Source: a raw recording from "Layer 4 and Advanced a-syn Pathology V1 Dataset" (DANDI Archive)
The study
Alpha-synuclein preformed fibrils, which seed Lewy-like aggregates, were injected into mouse primary visual cortex (V1), and neuronal calcium was imaged there in vivo months later. The file does not say whether this mouse received fibrils or was a control.

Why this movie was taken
It is one recording of many, collected to follow layer 4 activity 3-6 months after injection; this one is at 3 months. It is a visual stimulation run labelled DG (read as drifting gratings); stimulus times are not stored. Two-photon imaging of a live Scnn1a-Cre:GCaMP8s mouse; GCaMP8s, mainly in layer 4 excitatory neurons, brightens when they fire and does not label aggregates. Left: fluorescence, fixed contrast. Right: same field, dF/F above each pixel's 30th percentile in this clip, 0% (black) to +93% (white); fine speckle is noise, embossed edges are tissue motion. The 59.6 s excerpt uses raw frames 220-819 of 1500 (10 Hz), 4 averaged per frame, so 0.4 s apart; brief events are blurred. Frames were rigidly aligned and smoothed; bleaching was not corrected. Spatial scale unknown; the picture may be rotated or mirrored.

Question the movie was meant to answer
Which labelled cells, if any, change in fluorescence during the visual stimulation run, when, and is any change shared across the field?

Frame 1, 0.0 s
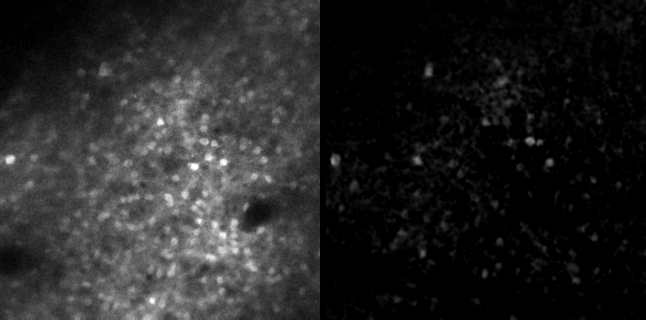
Layer 4 excitatory neurons of mouse V1 fill this plane: many small, round, closely packed somata sit in a diffuse glow of labelled dendrites and axons plus out-of-focus cells, and the two dark gaps are probably blood vessels, which carry no sensor. In V1 generally, these cells receive thalamic input from the eye and pass it on within the cortex, mainly to layer 2/3. When one fires, calcium enters through voltage-gated channels, binds GCaMP8s and brightens the soma, fading over hundreds of milliseconds. Gratings should drive cells tuned to their orientation and direction, while running or arousal can shift many cells together. Fibril-seeded alpha-synuclein could disturb this balance, but neither treatment nor aggregates can be read here.

At this moment the network is mostly quiet. A handful of scattered somata stand modestly above their own baselines, including a neighbouring pair and a cell close by, while most of the neuropil stays near its floor, so firing is sparse and not shared across the field. Some neurons bright in fluorescence show little dF/F, so their brightness probably reflects sensor level or resting calcium. The excerpt opens 22 s into the recording, so a grating may or may not be on.

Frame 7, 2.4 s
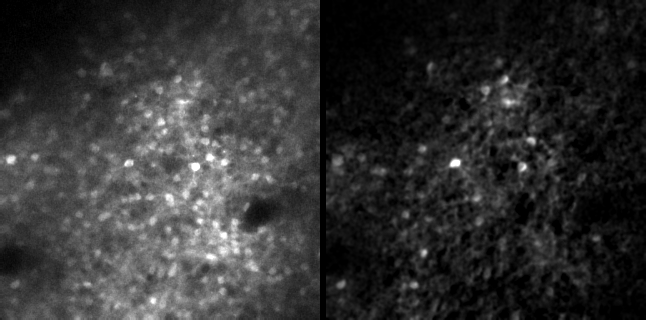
One layer 4 neuron goes from near its baseline to the strongest response in the field: it is faint at 0.4-1.2 s, climbs at 1.6 s and reaches the top of the dF/F scale by 2.0-2.4 s. A build-up over more than a second outlasts GCaMP8s's fast rise, so this cell is probably firing repeatedly and accumulating calcium, rather than emitting one spike. A second soma to one side joins at 2.0 s, and a small cluster elsewhere strengthens at 2.4 s together with the larger member of the earlier pair. The smaller member and the cell close by keep about the level they had at the start, so the new activity is added to theirs rather than replacing it. Active membership is therefore changing, as selective visual drive could produce, though spontaneous firing would look similar.

The neuropil also rises weakly over much of the field, perhaps from shared input or arousal acting on many dendrites and axons. Embossed edges at 2.0-2.4 s show that the tissue moved, so part of this diffuse rise, unlike the strong somatic one, may be motion.

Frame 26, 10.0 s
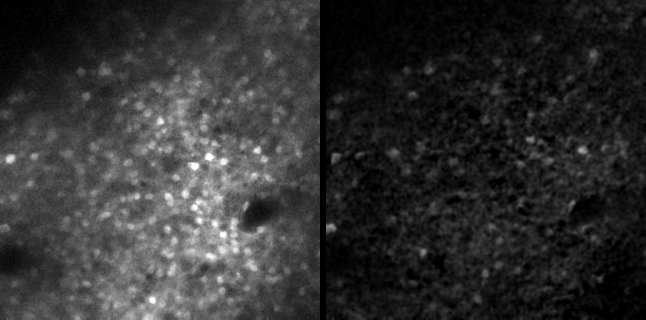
Layer 4 passes through its broadest diffuse rise so far, then its most active neuron winds down. Between 4.8 and 5.6 s labelled dendrites, axons and out-of-focus cells brighten over most of the field, to about 13% above baseline at 5.2 s, and several quiet somata join: one between the centre and the vessel climbs from about 20% to 88% within 0.8 s, with at least three others above 50%. The dim light over the vessel does not rise with the tissue, which favours shared input or arousal over a brightening of the whole image, though dark cell-sized spots in the haze suggest the tissue also shifted slightly.

The strongest neuron holds the top of the scale to about 5.2 s, then steps down through 8.8 s and by 10.0 s is near baseline. GCaMP8s normally decays much faster than this, so firing probably tapered off, although slow calcium clearance could contribute. The small cluster from 2.4 s fades soon after 5.2 s.

Other neurons take separate turns: a distant soma peaks at 7.6 s, while one near the vessel is stronger at 10.0 s. These staggered times fit different tuning or spontaneous firing.

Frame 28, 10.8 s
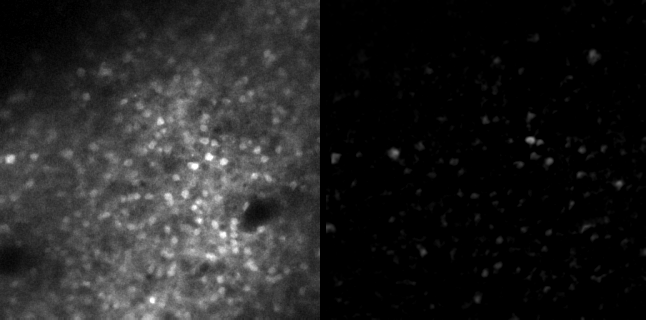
The diffuse signal from labelled dendrites, axons and out-of-focus cells now falls across the whole field, while selected layer 4 somata stay active. The neuropil is weakly raised at 10.0 s, mostly gone at 10.4 s and at its floor by 10.8 s, making this the clearest shared fall so far. Synchronous input may have dropped, for example as a grating ended or arousal fell. The same somata remain in view with the same sharpness, so a focus shift is unlikely to be the main cause; their contrast falls by about a third as much as the haze, so some overall dimming may be mixed in. It is not proof of network silencing.

Single neurons do not all follow the drop at first. One soma far from the vessel jumps at 10.4 s and is weaker at 10.8 s, a rise and decay fitting a brief burst of spikes. Another, with a dimmer neighbour beside it, holds steady and so stands out more clearly as its surroundings sink, while the cell that rose near the vessel fades. Firing therefore still differs cell by cell beneath the shared decline.

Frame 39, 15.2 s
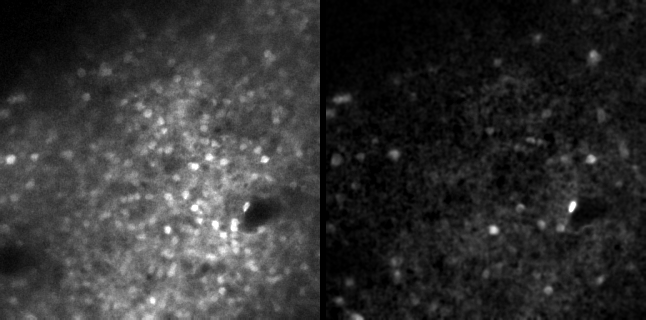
The layer 4 field recovers from a shared trough, then individual neurons fire strongly in turn. The drop deepens to 11.6 s, when nearly all somata as well as neuropil sit at or near their floor. By 12.4-12.8 s the neuropil rises again, consistent with returning synaptic drive or arousal. The dim scattered light over the nearby vessel recovers by at least as large a fraction as the tissue, so a proportional brightening of the whole image is not excluded. The arrangement and sharpness of the somata hardly change, which argues against tissue simply moving back into focus.

One soma is near its floor at 12.8 s, strong by 13.6 s and still raised at 15.2 s, which suggests repeated spiking; a neighbour peaks at 14.4 s and fades. A neuron against the vessel wall is moderately active from 12.8 s, then reaches the top of the scale at 15.2 s and brightens in raw fluorescence too. It does so in place, with no measurable shift of the vessel edge, so a burst is the likeliest reading. Faint lines beside it may be dendrites or the vessel's edge. Tuned visual responses and spontaneous firing both remain possible.

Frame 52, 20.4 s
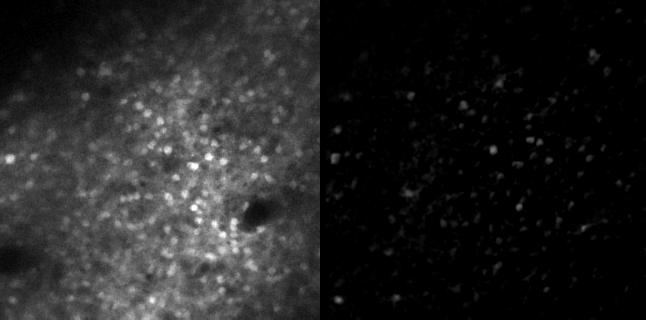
Layer 4 activity passes from one neuron to others before the field enters a second shared trough. The vessel-wall neuron's burst ends quickly: its signal has fallen well below its peak by 16.0 s and is near its surroundings by 18.8 s, as expected when spiking slows and calcium is cleared. Another soma becomes active at 16.4-16.8 s and stays high through 19.6 s, with peaks near 17.6 and 19.2 s, so it probably keeps firing. A third, farther from the vessel, peaks near 18.8 s and then weakens.

The neuropil dips at 16.0 s, recovers, then collapses between 19.6 and 20.4 s, when raw fluorescence also dims. Many somata remain faintly visible, as at 10.8 s, and their arrangement is unchanged, so a focus shift is unlikely to explain the fall. Synchronous input may have fallen, or the whole image may have dimmed; two troughs without stimulus times do not establish a grating cycle. The faint line beside the vessel is present at 20.4 s though its neighbouring neuron is nearly quiet, so it is probably the vessel's edge rather than that neuron's active dendrite.

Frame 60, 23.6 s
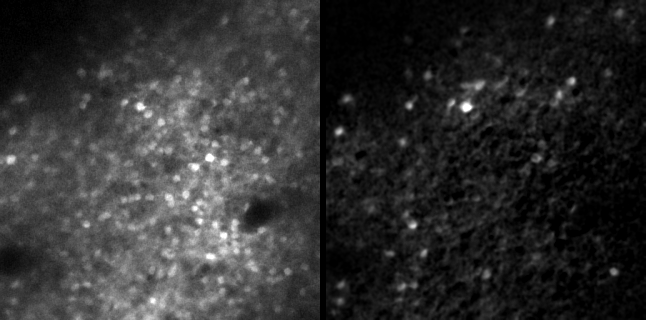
Layer 4 leaves its second trough in steps, then a scattered group of neurons becomes active almost together. The neuropil is lowest at 20.8 s, partly recovers at 21.6 s, sinks again at 22.0 s and rises by 23.2 s, so shared drive or overall brightness is fluctuating rather than switching once. One neighbouring pair of cells brightens during this lull, strongest at 22.4-22.8 s, then fades.

Between 22.4 and 23.2 s, about a dozen separated somata brighten; one reaches the top of the dF/F scale and also brightens in raw fluorescence, while an adjacent cell rises less and weakens by 23.6 s. Near-synchronous recruitment of a subset, with many neighbours still quiet, fits a grating driving similarly tuned cells, though a spontaneous or arousal-linked event could do the same. Embossed texture shows tissue motion too, which could explain the weak neuropil rise and a faint ring-like soma at 23.6 s, but hardly the strongest, compact responses.

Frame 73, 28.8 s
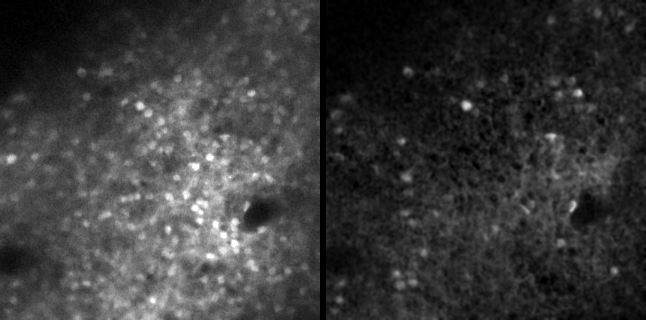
Layer 4 activity outlasts the near-synchronous recruitment, but only in some of its members. The strongest neuron dims by 26.4 s, strengthens again at 26.8-28.0 s and is still raised at 28.8 s, so it probably fires repeatedly or in renewed bursts. Its adjacent cell peaks near 25.6 s and fades. A distant soma jumps at 24.0 s, is strong again at 26.8-27.2 s and then weakens, and several others rise at 27.2-28.0 s. Such varied durations fit individual tuning or spontaneous spiking better than one common pulse. The ring-like soma fills in at 24.0 s and decays by 25.6 s, favouring real firing.

The neuropil drops to its floor for a single frame at 26.0 s while the active somata stay visible, so the diffuse signal and these cells can part company.

At 28.8 s the neuropil rises mainly around the nearby vessel, and the vessel-wall neuron and faint line reappear. Some somata also sharpen in raw fluorescence while others dim, so a shift in tissue depth probably contributes, though local synaptic drive remains possible. The vessel edge itself does not measurably move, so the wall neuron may again be firing.

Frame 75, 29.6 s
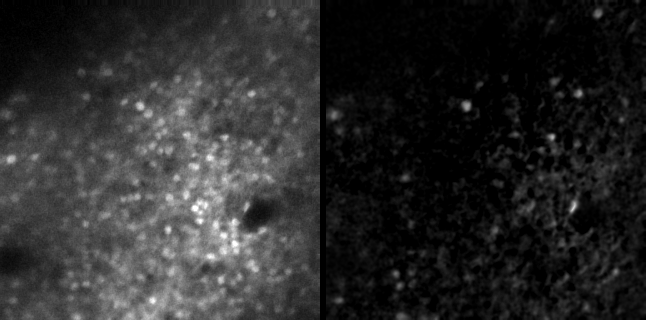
Layer 4 begins a third shared decline, and the fall is abrupt: the neuropil weakens only slightly by 29.2 s, then drops to its floor over most of the field at 29.6 s, as raw fluorescence dims. It stays patchily raised around the nearby vessel, so the loss is uneven. Synchronous input may have fallen, but a streaked frame edge at 29.6 s marks the largest alignment shift of the clip so far, and soma contrast falls with the haze, making tissue movement a strong contributor to this particular frame.

Several somata, including the neuron strongest at 28.0 s, remain above baseline but weaker, consistent with calcium clearing as firing slows. The vessel-wall neuron peaks at 29.2 s and narrows to a streak along the wall by 29.6 s, a shape that the tissue shift could produce, although its brightness stays well above its earlier quiet level. The faint line is already gone at 29.2 s.

Earlier lows at 11.6 and 20.8 s, with smaller dips at 16.0, 22.0 and 26.0 s, are unevenly spaced. They do not establish a regular cycle, whether of the stimulus or of vessel diameter.

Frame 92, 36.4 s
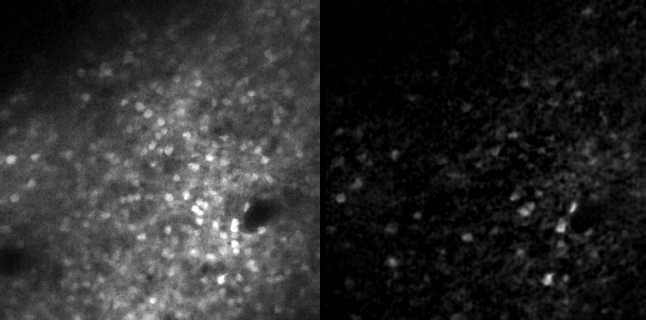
Layer 4 passes through a deep shared trough, partly recovers, dips again, and then a new set of neurons becomes active. Neuropil and most somata sit at their floor at 30.8-32.0 s, rise weakly at 32.8-33.6 s, sink again at 34.4-35.2 s and recover at 35.6-36.4 s. At the lows the haze is about a fifth below its usual level, yet the same somata keep their places and sharpness and their contrast falls less. Reduced shared drive, perhaps with some overall dimming, therefore fits better than a focus shift.

Individual firing still stands out. One soma, quiet at 29.6-30.0 s, is strong in both signals at 30.4-30.8 s and fades over about a second, probably a burst; its smaller rise at 33.6 s comes with the field and is less certain. By 36.4 s two others, one close to the vessel and one farther along, have risen from near baseline and brightened in raw fluorescence, while a small cluster visible since 32.8 s strengthens.

The vessel-wall soma fades to about 11% above baseline in the trough, then rises again to about 50%. The vessel edge beside it stays put, so firing is at least as likely as displacement.

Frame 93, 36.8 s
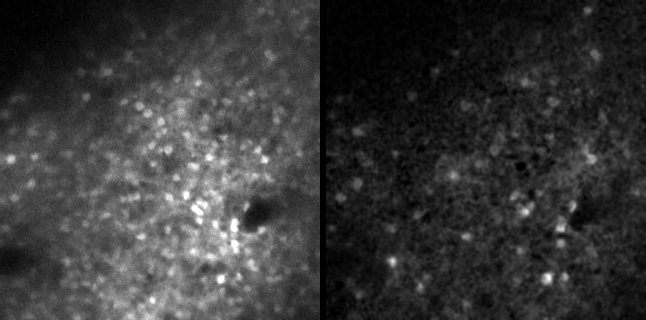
The diffuse signal from layer 4 dendrites, axons and out-of-focus cells rises across nearly the whole field within 0.4 s, as shared synaptic drive or arousal could produce. In layer 2/3 of mouse V1, stimulus-independent neuropil fluctuations are coherent over at least 200 µm (PMC5519560), so a field-wide rise of this kind is plausible physiology. The dim light over the vessel rises by a similar fraction, however, so a proportional brightening of the whole image, or a small return toward the usual focal depth, is not excluded.

On top of it, selected neurons brighten much more than their surroundings. One soma far from the vessel strengthens sharply, another appears from near baseline, and the strongest neuron climbs further while its small neighbour rises. Meanwhile a distant soma visible at 36.4 s fades, and one cell-sized spot, at a soma bright in raw fluorescence, stays at its floor. That mixture suggests selective firing within the shared rise, fitting tuned drive or a spontaneous event.

The vessel-wall soma stays about as bright but looks rounder, and the vessel edge beside it does not measurably move.

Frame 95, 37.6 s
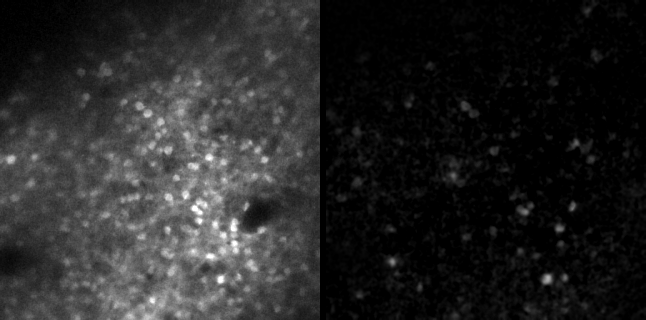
Layer 4's diffuse rise lasts only about a second: the neuropil weakens by 37.2 s, then drops to its floor across the field at 37.6 s as raw haze dims. GCaMP8s could follow a fall in shared input this quickly. However, the somata also return closer to their usual pattern and many look crisper in raw fluorescence as the haze sinks, so the end of a small depth shift probably contributes to this fall.

Selected neurons keep their signal: the strongest cell and its small neighbour, and several somata near the vessel, remain above baseline but dimmer. That fits calcium clearing as firing slows, or the common dimming. A neighbouring pair far from the vessel becomes clearer against the fall, either firing or coming into better focus.

The vessel-wall spot elongates at 37.2 s, then becomes compact while the field darkens. Its shape therefore does not simply follow the diffuse signal, and its slow fade suits calcium clearing in a cell whose firing is ending.

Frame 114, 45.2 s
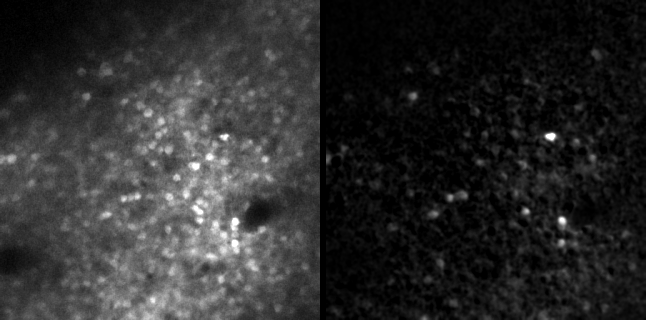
Layer 4 passes through two deep shared lows, then recruits a different set of neurons. Nearly every soma and the neuropil reach their floor at 38.4-39.2 s, weakly recover at 40.0-41.6 s and sink again by 42.8 s. Between the lows a few cells still act: one soma near the field's centre climbs to about 47% above baseline by 40.8 s against an almost dark surround, with a distant pair weaker. Somata stay equally sharp in raw fluorescence, so these lows mean signal near or below baseline, not proven silence; reduced drive or overall dimming fits better than a focus shift. The previously strongest cell fades to its floor by 42.8 s.

By 44.0 s several separated somata have brightened together. Two reach the top of the dF/F scale, one near the vessel and one farther away, and a short row of adjoining cells joins them. The neuropil rises mainly around the vessel, fitting local synaptic drive to a tuned subset or a spontaneous event, with motion possibly adding to the haze. At 45.2 s the farther soma is still saturated, possibly two touching cells, suggesting continued firing, while the near-vessel cell weakens and the nearby haze becomes fainter.

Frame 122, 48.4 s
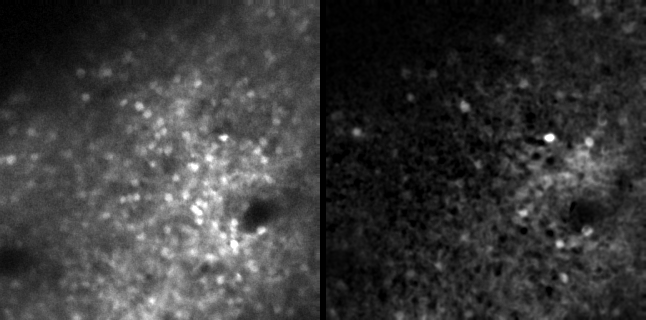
One layer 4 neuron keeps firing while the rest of its group drops out. Its dF/F stays at the top of the scale throughout, over 4 s since 44.0 s, far longer than GCaMP8s needs to decay, so spiking is probably sustained, though saturation hides any pauses. The near-vessel cell and the row of adjoining cells fade by about 46.4-47.2 s. Far from the vessel, an adjacent pair rises from 46.4 s, with one member still active at 48.4 s, and a more distant soma joins at 47.2 s. These staggered onsets again suggest individual tuning or spontaneous firing.

The neuropil, near its floor around the vessel at 46.4-47.2 s, brightens there at 48.0-48.4 s. Local synaptic drive could do this, but cell-sized dark spots open within the haze, some raw somata blur or dim, and a ring-like soma appears beside the vessel. That combination, resembling 28.8 s, favours a depth shift bringing different cells into the plane, and makes the similar perivascular rise at 44.0 s less secure as synaptic drive.

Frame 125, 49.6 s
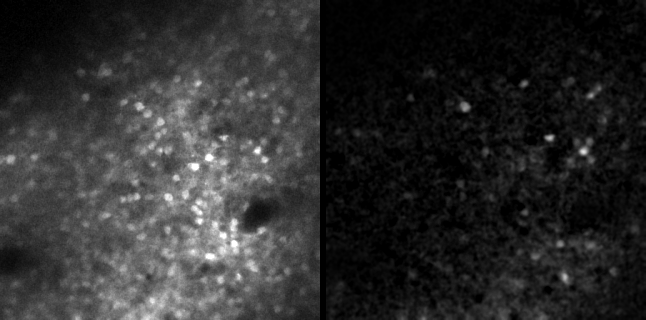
A local group of layer 4 neurons fires briefly as the field's sustained responder finally winds down. By 48.8 s two touching somata beyond the nearby vessel reach the top of the dF/F scale, one almost from the haze level; fainter neighbours, a more distant adjoining pair and a cell farther past the vessel rise with them. One of the two dims by 49.2 s, while the other outlasts it and stays bright in raw fluorescence, so they probably stop spiking at different times. Shared tuning or local input could recruit such neighbours, as could a spontaneous event.

The long-active neuron weakens from 49.2 s and is well below its peak at 49.6 s, consistent with slowing spikes and calcium clearance.

The perivascular haze thins and the neuropil nears its floor by 49.6 s, with raw haze dimming too. The ring-like soma beside the vessel is already fading at 48.8 s, supporting a passing depth shift, so focus may exaggerate the shared decline.

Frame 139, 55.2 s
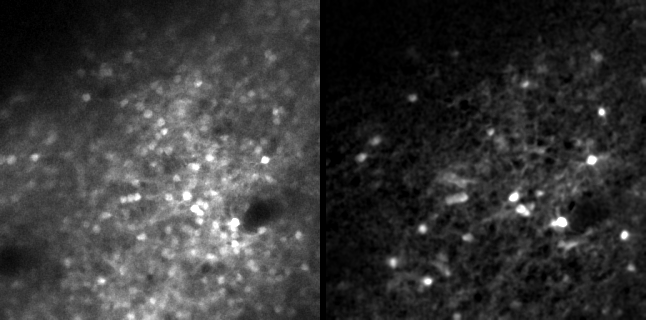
Layer 4 drops into another deep shared low, then produces the excerpt's broadest recruitment of neurons. At 50.4-51.6 s neuropil and nearly all somata lie at their floor; a few recently active cells fade more slowly, consistent with calcium clearing. The haze is about a fifth below its usual level while the same somata stay crisp and in place, so reduced input, perhaps with some overall dimming, is a better explanation of this low than focus.

Recovery is gradual from 52.4 s, mostly around the nearby vessel. One vessel-side neuron leads at 53.2-54.4 s, then by 54.8 s its larger neighbour saturates, and by 55.2 s about ten separated somata are strong across the field, with more than twenty clearly above their surroundings. Several were near baseline at 54.4 s and also brighten in raw fluorescence, so near-synchronous spiking is likely. The row of adjoining cells active at 44.0 s returns, as do the near-vessel cells from that event, which repeated drive to similarly tuned cells could produce, though spontaneous events could too.

Fine linear neuropil appears, possibly active dendrites and axons. Yet dark cell-sized spots open and other raw somata fade, so a depth shift probably contributes.

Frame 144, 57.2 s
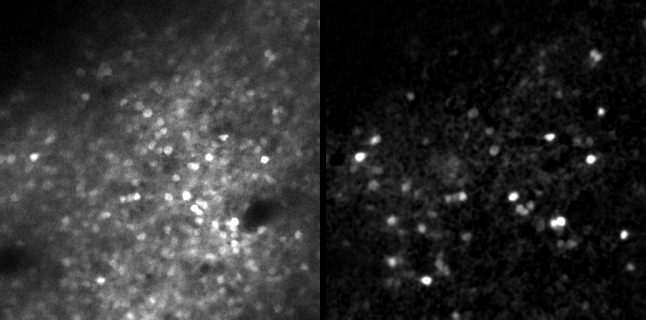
Layer 4 sustains the broad recruitment for at least 2 s in many of its members while new neurons join. The cell beside the vessel, the strongest soma nearby and several distant ones stay near the top of the dF/F scale through 57.2 s, which suggests continued spiking. The cluster of touching somata dims gradually, and one end of the adjoining row outlasts the rest, so firing ends cell by cell. A neuron beyond the vessel doubles abruptly, from about 43% at 56.4 s to 85% at 56.8 s; it is the same cell that fired for over 4 s from 44.0 s, so it has been driven again or has burst spontaneously. A far soma saturates at 56.8 s as its neighbour brightens. These cells also brighten in raw fluorescence, so fresh bursts are likely.

The neuropil falls by about half at 56.0 s, partly returns at 56.4-56.8 s and falls again at 57.2 s, uncoupled from this lasting somatic activity. Reduced shared input or focus changes could cause that. The fine lines at 55.2 s vanish as smeared somata resolve into separate round cells, so those lines were probably largely motion smear, not active processes.

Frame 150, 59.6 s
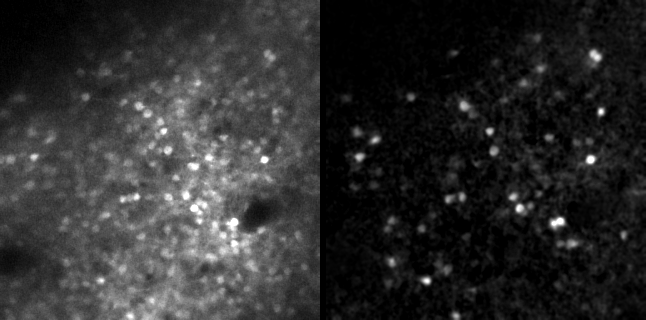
Layer 4 keeps much of the broad recruitment going to the end of the excerpt, while some members fade and a few neurons join. Of the cells clearly active at 55.2 s, more than half are still active at 59.6 s. The strongest soma near the vessel and the far soma that saturated at 56.8 s fade stepwise over about 2 s, and the cell beyond the vessel falls by half to 58.4 s, as slowing spikes and calcium clearance would produce. The vessel-side pair and a few distant cells stay strong, so their firing is probably sustained.

A distant adjoining pair strengthens again from 58.8 s. By 59.6 s several separated somata and one member of the touching cluster rise, some also brightening in raw fluorescence, so new bursts are likely. The neuropil rises at 57.6 s, collapses at 58.0 s and partly returns unevenly, with embossed texture at 59.2 s, so motion still confounds shared drive.

Across the excerpt, selective, staggered and sometimes near-synchronous somatic activity is well supported; field-wide modulation is real in the fluorescence, but its neural origin and its link to gratings remain unproven.

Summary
Layer 4 excitatory neurons in V1 receive thalamic visual input and pass it on within the cortex. When they fire, calcium enters and GCaMP8s brightens. Activity was sparse at 0.0 s, then one neuron fired strongly from 2.0 s and wound down by 10.0 s. At 5.2 s the neuropil rose over most of the field, its broadest rise, and several somata joined briefly. Other cells took separate turns, peaking at 7.6, 14.4, 17.6 and 18.8 s. Scattered neurons were recruited almost together at 22.4-23.2, 43.6-44.4 and 54.8-55.2 s, with different cells staying active for different times. One cell stayed at the top of the scale for over 4 s from 44.0 s, probably spiking repeatedly, and was strong again at 56.8 s. More than twenty cells were active at 55.2 s, the peak, and over half of them still at 59.6 s. Meanwhile the neuropil and most somata sank together around 11.6, 20.8, 31-32, 34.8, 38.8, 42.8 and 50.4-51.6 s. In these lows the haze fell by about a fifth and soma contrast by about half as much, with the cells equally sharp. Falling input or arousal, or a common dimming, fits better than a focus shift. Tissue shifts did accompany other moments, notably 28.4-29.6 and 48.0-48.8 s.

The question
The movie answers it partly. Which cells change, and when, is clear for the strongest: compact somata rise far above their neighbours, often in raw fluorescence too, as at 2.4, 15.2, 48.4 and 59.6 s. Near-synchronous recruitment of separated cells is well supported at 23.2, 44.0 and 55.2 s, but it involves subsets, not the whole field. Field-wide rises and falls of roughly 10-20% are real in the fluorescence, yet their neural origin is unproven. A spontaneous run from the same mouse, a month later, shows shared swings of similar size, so they need not be visual. A weak 4 s rhythm in the field signal is present here and clearer in four other grating runs of the dataset, but not in that spontaneous run. It may be the stimulus cycle; it is too faint here to assign any response to a grating. Nothing here shows an effect of alpha-synuclein.

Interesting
1. Some neurons return. The set active at 44.0 s, including near-vessel cells and a row of adjoining cells, overlaps the set at 55.2 s (correlation 0.51, above the 99th percentile of time-shuffled traces), while the set at 23-24 s does not. This could mean shared tuning or recurring ensembles. Slow drift of the imaged plane may also make nearby times look alike. Moderately sure; test by aligning motion-corrected traces to stimulus and running logs.

2. One soma beside the vessel stays bright in raw fluorescence yet never exceeds about 20% dF/F, little more than the field's own swings. It may have high resting calcium, heavy sensor expression or poor health. Low confidence in the cause; test with calcium-lifetime imaging or a calcium-independent co-label, then post hoc staining for phosphorylated alpha-synuclein.

3. Neuropil sinks irregularly while some somata stay active (26.0, 56.0-57.2 s). This could be slow input or arousal changes. Blood absorbing light is another candidate, but published changes with an activity-independent label average only about 1% in layer 2/3 of V1 (PMC12119086), and the vessel in view does not widen in the lows. Low confidence in a neural origin; test with a calcium-independent reference label, pupil and running records, and multi-plane imaging.

